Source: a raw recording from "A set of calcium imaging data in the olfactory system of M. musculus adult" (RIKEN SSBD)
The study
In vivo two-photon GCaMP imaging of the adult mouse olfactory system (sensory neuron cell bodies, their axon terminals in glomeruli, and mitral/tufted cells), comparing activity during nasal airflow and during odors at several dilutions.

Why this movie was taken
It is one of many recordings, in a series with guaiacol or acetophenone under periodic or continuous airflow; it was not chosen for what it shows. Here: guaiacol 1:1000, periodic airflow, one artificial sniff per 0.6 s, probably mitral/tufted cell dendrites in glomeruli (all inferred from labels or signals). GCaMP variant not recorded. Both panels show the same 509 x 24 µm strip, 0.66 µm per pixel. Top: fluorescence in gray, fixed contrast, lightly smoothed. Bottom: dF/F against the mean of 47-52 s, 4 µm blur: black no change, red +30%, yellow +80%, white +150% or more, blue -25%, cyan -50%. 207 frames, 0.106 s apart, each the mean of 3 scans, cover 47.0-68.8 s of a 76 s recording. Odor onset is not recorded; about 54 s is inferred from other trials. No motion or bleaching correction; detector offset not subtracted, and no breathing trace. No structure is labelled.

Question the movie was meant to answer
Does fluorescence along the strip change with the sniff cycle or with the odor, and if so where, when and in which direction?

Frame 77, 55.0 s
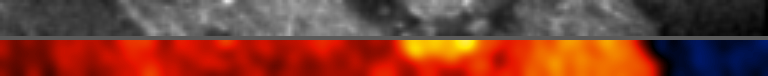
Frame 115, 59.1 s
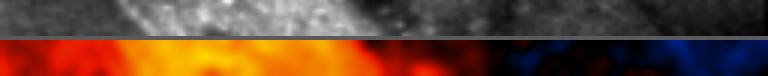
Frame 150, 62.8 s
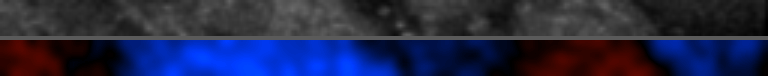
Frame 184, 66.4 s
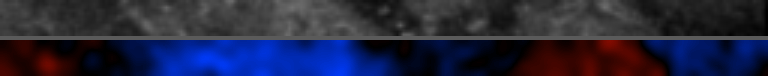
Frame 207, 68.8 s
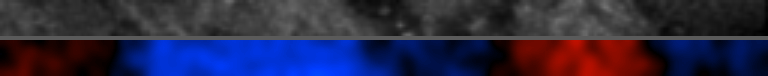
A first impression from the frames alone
An amplified glomerulus drops below its airflow range, skips a sniff and recovers over seconds while its neighbour keeps firing. Seen: after the last peak at 60.1 s, calcium falls to about 35% below the mean, against about 22% below in pre-odor troughs. One sniff gives no burst, and peaks then climb stepwise until about 64.4 s. The smaller territory fires through the missed sniff. Inference: the aftereffect is specific to the strongly driven glomerulus and blocks its airflow response, as receptor desensitization, presynaptic or interneuron inhibition, or dendritic after-hyperpolarization could do. It implies that an odor temporarily erases a glomerulus's mechanosensory or airflow signal.

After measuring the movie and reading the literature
Glomerulus misses one sniff after odor stops
In all four recordings with rhythmic air puffs, one patch of a mouse's smell-processing centre failed to answer the first puff after a strong odor ended, while one nearby patch kept answering and another lost its rhythm for longer.

Not testable here: blank-valve trials, airflow, focus depth, sensory axons and blockers. Against the reader: the aftereffect is not confined to the strongest territory.

In this strip of olfactory bulb a large territory (A) and a smaller one (B) brighten once per artificial sniff, in roughly opposite phase, before odor. Guaiacol amplifies A for about ten sniffs. When odor ends, A's calcium falls straight through the next expected burst. The missed burst appears in 4 of 4 periodic trials, at 0.08-0.13 of its usual size. Because the decay used was estimated from that same fall, I varied it widely: the burst never exceeded 0.36, and artificial bursts placed there were recovered. 'Strongly reduced, to a third or less' is therefore safe; 'absent' is the best estimate. B keeps firing in all four.

The deep undershoot is consistent with simply skipping a burst: one extra cycle of decay predicts -60 to -61 units, and -56 to -61 was seen, although the floor came from the same data. In guaiacol bursts rebuild over several sniffs; in acetophenone the second is already 0.73-0.98 of normal.

In movie 147 the odor and the missed burst both come about one sniff later, so the event follows offset. In 2 of 2 continuous-flow trials A also drops, without any sniff rhythm. Each frame averages three scans over 0.106 s, which blurs but cannot remove a 0.6 s cycle, and B's cycle survives the same processing. The excerpt ends at 68.8 s, so full recovery of slow tails is unseen. Smoothing and contrast do not explain it: no black clipping. Lateral shift is small and neighbours' structure holds, but an axial shift cannot be excluded.

A region left of A, in phase with it, loses most of its rhythm for at least 6 s in 4 of 4 periodic trials. Neighbours thus differ in how long they are affected, and drive alone does not order them.

I read this as a brief suppression after odor. Receptor adaptation, presynaptic inhibition and bulbar inhibition are all untested, and so is whether the airflow burst is mechanosensory. Six recordings show one field, presumably one mouse, so no claim is made for glomeruli in general.

The nearest paper opened reports mitral/tufted cells signalling concentration decrements sniff by sniff; the suppressed airflow burst is what remains, unless the unread source paper plots it. Acetophenone overshoot is weak evidence: B grows too in one of two trials.

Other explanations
1) The valve alters one air pulse: against, B's bursts persist in 4 of 4 and A drops under continuous flow in 2 of 2; not excluded because A and B fire in roughly opposite phase, so they may report different parts of the flow, and left, in phase with A, also loses rhythm. About 12%. 2) Focus or motion: lateral shift ≤0.36 px, neighbours unchanged, uniform drop; axial shift confined to A cannot be tested without a z reference. About 3%. 3) Sensor decay hides the burst: varied decay and injection control limit a hidden burst to about a third. About 2%. 4) A separate undershoot below rest: not needed in periodic movies, where one skipped cycle predicts -60 to -61 and -56 to -61 was seen; the floor (-62) came from the same data, so this is consistency, not proof. In continuous movies the drop is below the tonic level. 5) Bleaching/drift for the long tail: in 145/146 A and B both end 9-13 units low; in 151/152 A ends -10 to -11 and B +2 to +7. 6) Residual odor or light scattered between regions: not excluded for left and middle.

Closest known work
Nearest opened: PMC6397952 (passages read): some M/T cells signal concentration decrements on a single-sniff timescale, with history-dependent adaptation proposed. Same: a change in concentration alters the next sniff's response. Different: spikes and odor steps, no airflow burst after odor. Left as new against it: suppression of one territory's airflow burst at odor offset. Others: PMC8059884 (passages read): M/T suppression usually accompanied by reduced glutamate input; suppression window ends 500 ms after offset. PMC3578271 (passages read): juxtaglomerular cells that fire at odor offset. PMC13116878 (passages read): airflow contributes to basal glomerular activity. PMC4672005 (passages read): M/T adaptation to odor. PMC3610170 (passages read): offset responses can follow sniff bursts; sniffing here is inferred to be artificial. PMC8578712 (passages read), PMC8127944 and PMC8275716: passages show no such aftereffect. PMC3761593 (odor afterimage, Patterson 2013) not openable: a lead from memory only.

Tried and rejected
Colour dF/F decoding was too noisy (mean colour error 8-12), so the gray panel was used. Motion, clock-fixed artefact, clipping and decay masking were tested. Specificity to A was tested and failed for the left region. Acetophenone overshoot as an A-only effect holds in 1 of 2 trials. Scaling with drive is not testable: the middle region, at least as strongly driven by acetophenone, also drops but slowly, while B at mean +36 to +45 shows no missed burst. One script failed and was rerun. No searches left.

